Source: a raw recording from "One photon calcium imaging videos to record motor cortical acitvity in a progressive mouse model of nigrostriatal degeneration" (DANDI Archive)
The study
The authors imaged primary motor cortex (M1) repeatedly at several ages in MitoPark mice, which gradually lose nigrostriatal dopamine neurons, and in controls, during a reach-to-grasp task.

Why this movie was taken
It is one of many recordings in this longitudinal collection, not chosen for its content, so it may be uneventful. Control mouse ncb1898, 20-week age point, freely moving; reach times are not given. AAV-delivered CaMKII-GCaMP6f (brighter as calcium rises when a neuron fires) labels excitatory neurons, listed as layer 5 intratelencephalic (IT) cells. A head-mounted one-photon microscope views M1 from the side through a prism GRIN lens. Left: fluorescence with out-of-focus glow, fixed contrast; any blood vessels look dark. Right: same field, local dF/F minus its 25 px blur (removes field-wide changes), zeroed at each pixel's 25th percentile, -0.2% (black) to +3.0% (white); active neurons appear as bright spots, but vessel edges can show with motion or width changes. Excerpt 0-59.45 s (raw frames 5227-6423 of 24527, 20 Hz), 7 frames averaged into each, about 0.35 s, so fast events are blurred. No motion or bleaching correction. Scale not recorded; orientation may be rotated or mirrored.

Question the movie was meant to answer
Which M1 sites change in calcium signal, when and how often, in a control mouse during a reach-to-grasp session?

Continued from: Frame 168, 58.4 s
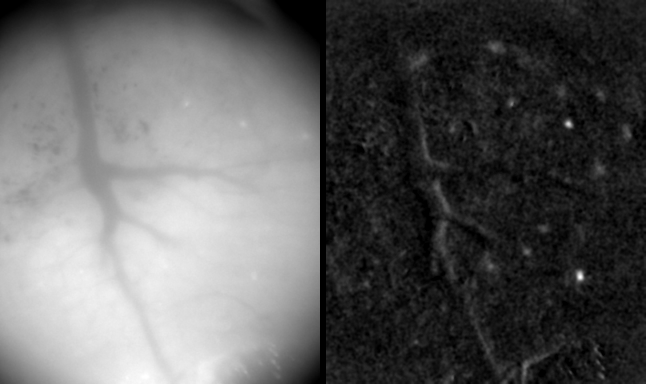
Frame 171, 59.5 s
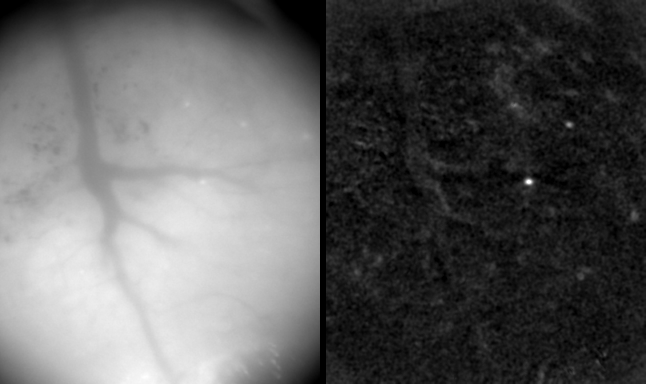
The layer 5 group finishes dispersing, and as it falls quiet one neuron just below the upper vessel branch starts a strong burst. That cell is undetectable at 58.8 s, faint at 59.1 s and by far the brightest at 59.5 s, also in the raw fluorescence. Its position matches the cell that burst near 11.5, 13.6, 17.5, 43.4 and 50.4 s, so this is its sixth clear burst of the minute. The neuron far below the side branches declines steadily from 58.4 s to about a quarter of its peak by 59.5 s, as expected when a short burst ends and calcium is cleared. The compact cell above the branch's end dims more slowly and is still raised, so its long activity is ending.

Relief leaves the trunk by 59.1 s and follows the upper branch instead, suggesting movement in another direction. It weakens by 59.5 s as the new cell brightens, so displacement does not explain that burst. A diffuse patch around the steadily fluorescent point could be neuropil or out-of-focus activity. Over this minute, individual cells fire repeatedly in changing combinations, but without reach times their link to behaviour remains open.

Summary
Layer 5 excitatory neurons in M1 integrate cortical and thalamic input and, if intratelencephalic as listed, send it to other cortical areas and striatum. Firing admits calcium, so GCaMP6f reports bursts, with decay outlasting the spikes; isolated bursts here halved in about 0.7-1 s. Over this minute activity was sparse, usually two to eight sites at once, and kept changing hands. One neuron above the end of the upper vessel branch stayed bright from 0 to about 5 s. Cells around that branch overlapped at 11.2-11.9 s, then fired out of step to 18.9 s. After a lull near 21-23 s, neurons near and across the lower trunk stayed active for seconds, until about 29-32 s. Broader groups formed near 35.3, 43.0, 50-52 and 55.3 s, the last within about 0.7 s, and each dispersed cell by cell. A strong burst just below the upper branch ended the excerpt. Shared drive may start groups, but onsets were not clearly more clustered than independent firing would give. Vessel-edge relief showed repeated tissue movement of under one pixel, probably from the moving animal.

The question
Partly answered. The movie shows which sites change and when, and several cells can be followed by position. The cell just below the upper branch burst six times (near 11.5, 13.6, 17.5, 43.4, 50.4 and 59.5 s). Its neighbour beside the branch burst near 11.2, 15.4, 36.0, 45.5 and 51.6 s, with a smaller rise at 39.9 s. An elongated cell beyond the lower side branch burst near 12.6, 14.7, 26.6, 35.7, 47.2 and 49.3-50.0 s. The cell above the upper branch's end was active at 0-5, weakly near 10, at 20.6-22.4, about 32-44 and 48.6 s to the end. The cell far below the side branches fired at 19.9, 53.4 and 58.4 s. Others fired once, such as the third cell of the 11.5 s cluster. Spike rates remain uncertain because frames are averaged and weak events near vessel edges are confounded by motion. Without reach times, no site can be linked to reaching.

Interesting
1. Some neurons stay above half their peak for three seconds or more (about 54.9-58.4 s above the upper branch, 25.5-29.0 s beside the lower trunk, 23.4-32.2 s across it), while others halve within about one. This could reflect sustained firing during posture or preparation, or different cell types. I am fairly confident of the durations, not the cause. Motion-corrected spike inference aligned to limb tracking, with labelling by projection target, would test it.

2. The same sites recur with different partners, and the 11.2-11.9 s overlap soon broke up. Within this minute, about one-second clusters of onsets did not exceed chance when each site's onsets were shifted in time (p about 0.1-0.25), although four extra coincident onsets added at three times would have been detected. The groups may therefore be partly chance overlap, and confidence in shared drive is low. Pairwise correlations across the whole session would test it.

3. Tissue displacement preceded or accompanied group recruitment near 50 and 55.3 s, but over the minute the number of active sites did not follow displacement or its speed (correlation about 0.1). Movement-related input is possible but unsupported here. Head acceleration and video, with an activity-independent reference fluorophore, could separate neural recruitment from artefact.

